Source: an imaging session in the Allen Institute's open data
# A motor cortex neuron earns water by joining its neighbours, half of the time

About nine times a minute, a small group of cells in one mouse's motor cortex became active together for a second or two. They did so at rest, and at about the same rate once a neighbouring neuron had been put in control of a water spout. That neuron joined roughly half of these surges. When it joined during a trial, the spout usually arrived and the mouse drank. When the mouse failed, the group had usually surged anyway, and the one cell that mattered had stayed out.

Tasks like this are designed to make the chosen neuron more active. This one never grew stronger. It earned 92 rewards in 20 minutes with bursts like those it already made at rest, and the bursts came later as the session went on. The recording shows an existing pattern of cortical activity being put to use, interrupted by each drink, and gradually slowing.

## The circuit and the task

Layer 2/3 of motor cortex is a network of interconnected excitatory and inhibitory cells that receives input from sensory cortex and thalamus and drives the deeper output layers. Animals can learn to control single motor cortex neurons for reward, as Fetz showed in 1969. Because the experimenter decides which cell counts, such a brain-computer interface reveals how a circuit finds and drives one of its own members.

Here 33 hand-picked cells were imaged 58 times a second, 150 micrometres deep in the primary motor cortex of a water-restricted, four-month-old female mouse. They were neighbours in the sense of sharing a field about a millimetre wide. Their fluorescence reports calcium, an indirect measure of firing, and is given as the percentage rise above each cell's quiet level. The mouse carried a Cas9 transgene, but the records name no gene edit, calcium indicator or cell type. Her training history is also unstated. She succeeded from the first trial and typically collected the water within a tenth of a second, which suggests she knew the routine.

After about 100 seconds of rest, the task began. A tone opened each trial, and the brightness of one cell, the conditioned neuron, set the speed of an approaching spout, with the control signal lagging by about 40 milliseconds. If the spout covered 7 millimetres within 10 seconds, the trial was a hit and a lick released water. The next tone came about four seconds later, provided the neuron had briefly fallen quiet. Around trial 14 the rule was made harder, so that the same activity moved the spout only 53% as fast. The first 14 trials were all hits, as were 80 of the remaining 102, though two went uncollected. The median time to a hit rose from 2.2 to 6.2 seconds.

## What the conditioned neuron did

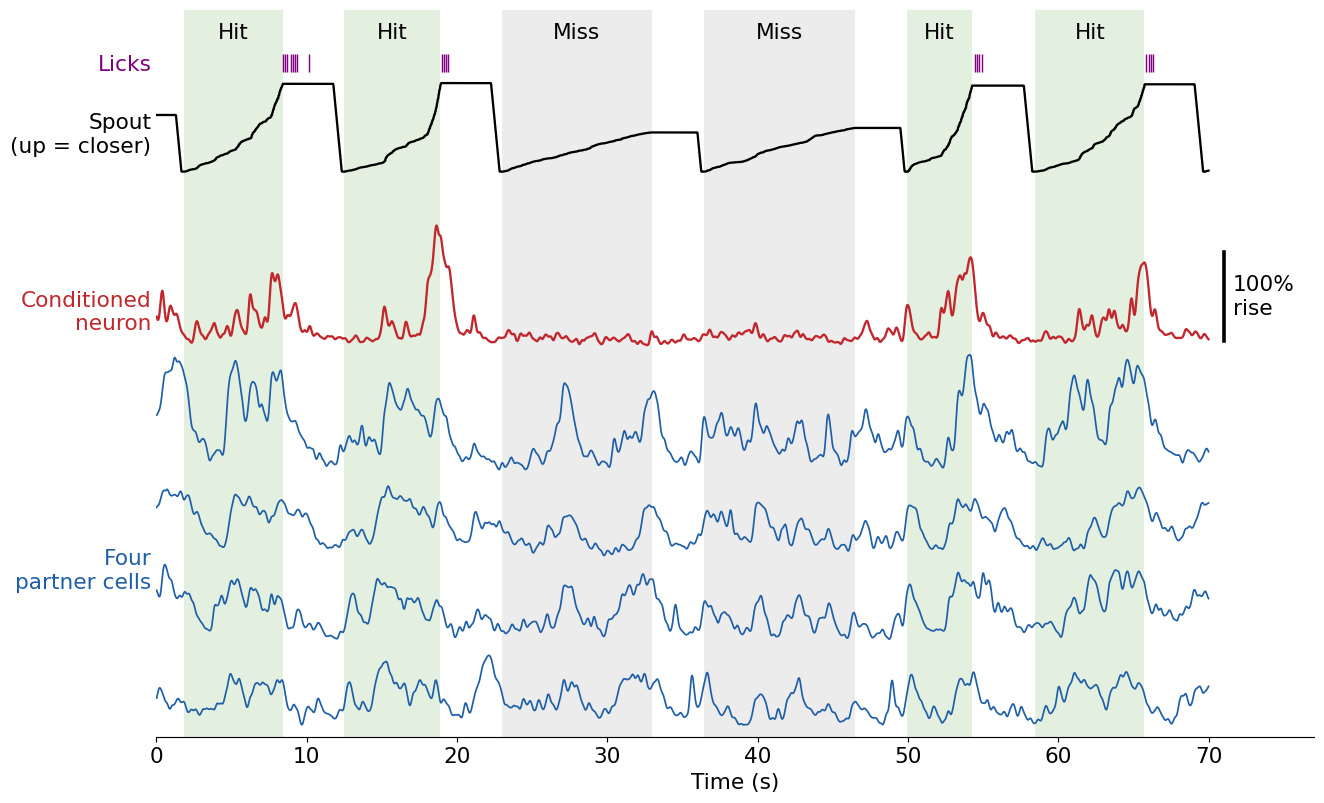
**The neuron won with single long bursts that never grew.** The six trials above show the pattern. The spout creeps forward while the conditioned neuron (red) is quiet, then rushes in when it bursts. Counting every episode that exceeded a 60% rise, the neuron made 102 bursts, five a minute. A typical burst lasted 1.9 seconds and doubled the cell's brightness. Under the harder rule, bursts supplied about two thirds of the drive on a successful trial. The remainder came from small fluctuations and measurement noise, which advanced the spout about 0.4 millimetres a second. That was not enough on its own: missed trials typically ended 3.9 millimetres along.

The median burst peaked at 106% in the first half of the session and 105% in the second. Average activity was 17% in the task and 16% at rest. The resting period held six bursts, of similar size, which is too few to say whether the task made them more frequent. Had the resting activity been driving the spout under the harder rule, it would have succeeded about 66% of the time, against the 78% actually achieved. This is a rough comparison, but it suggests that much of the success needed no new learning.

That differs from the average result in a closely related task, where conditioned neurons roughly doubled their activity within 40 trials, although sessions varied widely (Daie and colleagues, 2026, preprint). One possible reason is that this cell was already good enough. With most trials rewarded, there may have been little pressure to change.

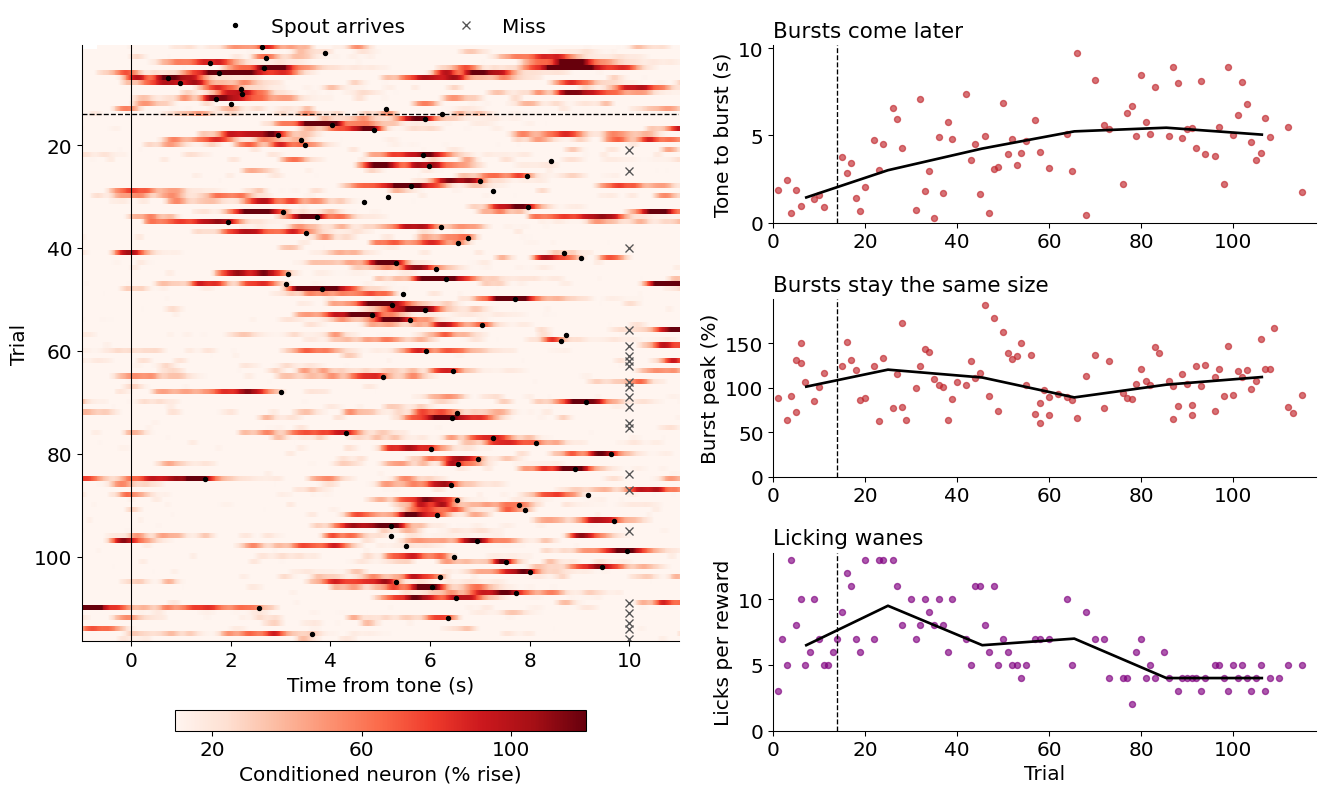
**The bursts drifted later.** Each row on the left is one trial, and the dashed lines mark the change of rule. The tone itself barely moved the neuron, which changed by about 1% on average. Its burst began a median of 3.8 seconds after the tone in trials 15 to 55, and 5.4 seconds after it in trials 76 to 116. The rule was the same throughout those trials, and the trend is unlikely to be chance (rank correlation with trial number 0.38, p = 0.0005). A slight dimming of the cell slowed the spout's creep and left more time for late bursts, but early bursts really did become rare: one began within 3.5 seconds on 41% of the earlier trials and 7% of the later ones. The still shorter delays of the opening trials are partly a product of the easy rule, which ended trials before a late burst could occur.

Licking waned over the same period, from about eight licks per reward to four. Falling thirst is therefore a plausible cause of the delay: the circuit could still make a full burst, but took longer to start one. The evidence is only a shared trend, however. Once that trend is set aside, the licks on one trial did not predict the delay on the next. Fatigue, or learning that waiting lets the spout creep closer for free, could also contribute.

## The group behind the burst

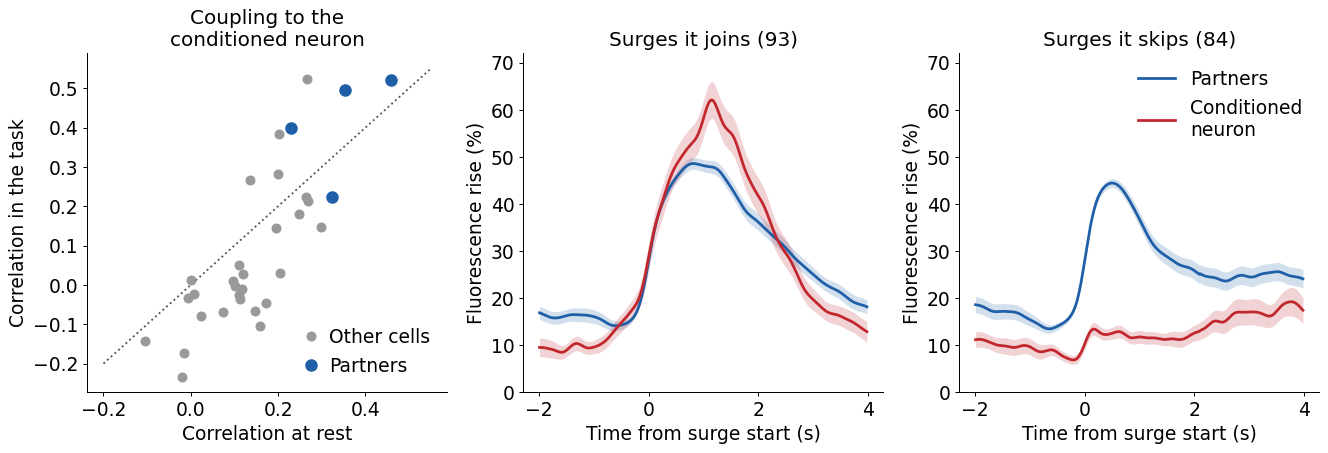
**The neuron's allies were in place before the task began.** In the second or so before reward, 11 of the other 32 cells were more active than chance timing would allow, and four were less active. The approach to reward thus involved more than a third of this small sample. Four of the rising cells, called the partners here, formed a tight group that rose early and fluctuated together, with pairwise correlations of 0.39 to 0.67.

The left panel shows that cells coupled to the conditioned neuron at rest were largely the ones coupled to it during the task, even with periods of licking left out. The resting and task patterns agreed with a correlation of 0.81. The relationships present in the short rest were enough to predict the neuron's activity from its neighbours over the following 20 minutes (correlation 0.56, against less than 0.1 with the timing scrambled).

Shared input or recurrent connections probably bind these cells together; correlations cannot tell which. The result fits work in monkeys, where rapid interface learning largely preserves the existing patterns of joint activity (Sadtler and colleagues, 2014; Golub and colleagues, 2018). A plausible guess is that the surges accompany a movement or postural effort that the mouse also makes spontaneously. Body movements other than licking were not measured for this account.

**The group surged almost twice as often as the neuron burst.** The partners made 177 surges, meaning episodes in which their joint activity climbed more than one standard deviation above its mean. The rate was 8.7 a minute, both in the task and at rest, which held only 15. Of the conditioned neuron's 102 bursts, 90 fell within a surge, although surges filled only about a third of the time. The partners tended to start first, by a median of 0.2 seconds, but the order was reversed in a third of cases.

The dependence ran mostly one way. The neuron joined 93 surges and skipped 84. As the middle and right panels show, the partners began both kinds alike, and their activity in the first 0.6 seconds did not distinguish the two. Nor did any recorded cell reliably foretell the outcome a second beforehand, although the neuron itself was often already rising as a surge began. Joined surges did go on for longer, 2.2 seconds against 1.3, and reached higher peaks. The neuron joined about 70% of surges that passed two standard deviations and about 40% of smaller ones.

This changes the meaning of a miss. On 19 of the 22 missed trials the partners surged at least once without the conditioned neuron. Between trials 56 and 75 the mouse missed 11 of 20 trials, yet the group surged 9.8 times a minute, compared with 9.2 before and 7.9 afterwards, when performance was good. Fewer drinks left more time for surging, but even within trials the rate matched that of the good run that followed, at about 10.5 a minute. The share of surges that the neuron joined fell from 56% to 32% and then recovered to 63%, as a run of misses would partly imply. The partners stayed busy, but the neuron was not alone in flagging: another cell coupled to it fell from 28% to 15% during these trials.

The conditioned neuron may have a high threshold, so that only sustained drive recruits it. It may instead need a second input that the partners do not receive. The closed loop offers a third possibility: once the neuron joins, the spout accelerates, and that feedback could prolong the whole surge. On any of these accounts, the state that the mouse could readily produce was an imperfect handle on the cell that paid.

## What reward does to the circuit

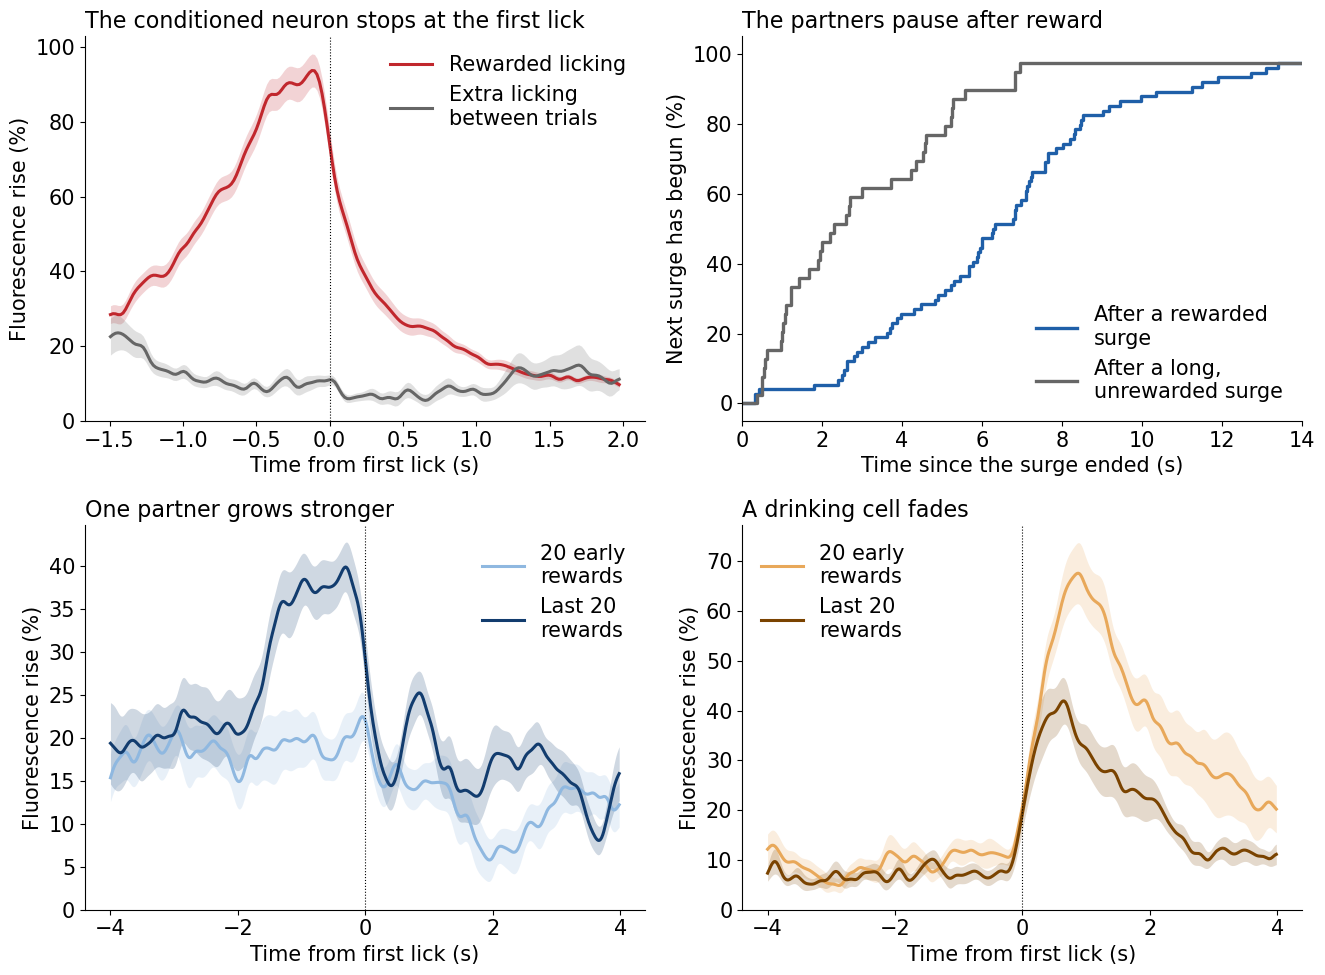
**The burst ended as licking began, and the group then paused for seconds.** The conditioned neuron climbed for over a second, peaked 0.1 seconds before the tongue first touched the spout, and lost half its signal in the next 0.2 seconds (upper left; shading is the standard error). The fall thus began before any water arrived. Some rise before reward is guaranteed, because the rise brings the spout. The abrupt stop is not guaranteed. When the neuron was strongly active just before a rewarded lick bout, its signal halved within 0.6 seconds in 83% of cases. From similarly active moments with no licking, it halved in 28%. The stop was less sharp in the first dozen easy trials, when bursts often ran on into drinking.

The neuron was not simply commanding the tongue. It stayed near its quiet level during 24 extra bouts of licking between trials, most of them soon after a drink.

After a rewarded surge, the partners waited a median of 6.3 seconds before surging again. After unrewarded surges of about the same length, they waited 2.3 seconds (upper right). Exhaustion from the surge itself therefore explains little of the pause. The gap between trials does not explain it either, since misses were followed by a similar gap and the partners did not quieten then. The conditioned neuron behaved in the same way. It began a burst within six seconds of the end of 11 of 21 missed trials, but only 10 of 78 rewarded ones. The partners' recovery also slowed: six to eight seconds after a reward, their activity averaged 28% in trials 15 to 55 and 19% in trials 76 to 116.

The likeliest reading is that obtaining water and drinking it are competing states of this circuit, and that the switch to drinking withdraws the drive to the group or inhibits it. The spout's arrival, licking and water came together, so their parts in the pause cannot be separated. The pause has a useful consequence, since it covers the interval in which a burst would be wasted. In all, 86% of bursts began during trials, which occupied 61% of the session. A circuit that stops for each drink and restarts several seconds later can look well timed without relying on the tone. The partners did register each new trial, however, rising briefly by about 5% between the spout's withdrawal and the moments after the tone.

## The other cells

**The clearest gains occurred in cells that did not control the spout.** One partner nearly doubled its activity before reward, from 19% to 36%, between the first 20 and the last 20 rewards under the harder rule (lower left). Its baseline brightness changed by only 1%, and it also grew during unrewarded surges, which argues against a slow drift in the image. Less reliably, another cell went from 14% to 32%. These were the largest gains in the sample, and two other cells fell, from 22% to 9% and from 14% to 4%. The conditioned neuron went from 66% to 62%, although the reward rule itself tends to hold that figure steady. If reward strengthens whichever cells were active just before it, it could strengthen bystanders in this way. That is a guess, and a slow change in posture or effort would look the same.

One cell, the one that flagged during the run of misses, was nearly silent at rest, exceeding a 60% rise only 0.3% of the time. It first crossed that level 15 seconds into the task and spent 12% of the task above it. No equally long stretch of the task was as quiet as its rest. It was active both before and after reward, and its correlation with the conditioned neuron rose from 0.27 to 0.52. This is the most striking exception to the stable picture above. Such quick recruitment suggests an input switched on by the task more than the slow building of new connections.

Another cell was quiet during the approach and active during drinking (lower right). Its response halved over the session, from 57% to 29%, while its initial rise stayed about the same. It probably follows the length or vigour of drinking, which was shrinking.

**A third of the cells fired sparsely and stood outside the group.** Eleven cells produced brief, isolated transients, between 0.8 and 3.2 a minute each. Across 434 such events, the median rise was 72% and the median width at half height was 0.24 seconds. The conditioned neuron's bursts stayed above half height for about a second, so they probably reflect sustained firing and not merely a slow indicator.

These sparse cells were almost unrelated to the conditioned neuron, with correlations between −0.09 and 0.12. Only 9% of their events fell within its bursts, somewhat below the 12 to 20% expected by chance. Together they predicted 2% of the variation in its activity in held-out stretches of the session, whereas the four partners predicted 34% and all 32 cells 40%. The surges therefore reach a selected set of cells and leave others alone.

Sparse firing is typical of layer 2/3 pyramidal neurons. The partners' continuous fluctuations would suit either inhibitory interneurons or unusually active pyramidal cells. If they are inhibitory, they may be reporting a surge in unrecorded excitatory cells and holding the sparse cells down. Nothing here identifies them.

## How far the evidence reaches

The signals were not corrected afterwards for brain movement or for light from surrounding tissue. A general glow cannot easily explain the group, because the sparse cells did not share it. No two signals shared enough moment-to-moment noise to suggest that one cell had been counted twice. In the last six minutes the image drifted and two cells, one a partner, dimmed by a fifth or more, but the growing partner had made most of its gain by then.

Movement matters more. The brain shifted sideways by about 4.5 micrometres during drinking, compared with about 2 just before reward. At the onset of licking, 24 of the 33 signals changed, some upwards and some downwards, and several of the brief steps are probably cells moving relative to the focus. They should not be counted as reward responses. Movement may also sharpen the conditioned neuron's fall and contribute to the drinking cell's signal. It is a poor explanation for a pause that outlasts the shift by seconds, or for the coupling between the neuron and its partners. That correlation was 0.52 overall and still 0.45 at moments with no licking and no measurable sideways shift.

This is one session in one mouse, and the fractions describe 33 chosen cells. Within those limits, success usually involved two separable events: a familiar local surge started, and one particular neuron joined it. The first became slower to follow each drink. The second failed about half the time, and 20 minutes of reward did not make it dependable.

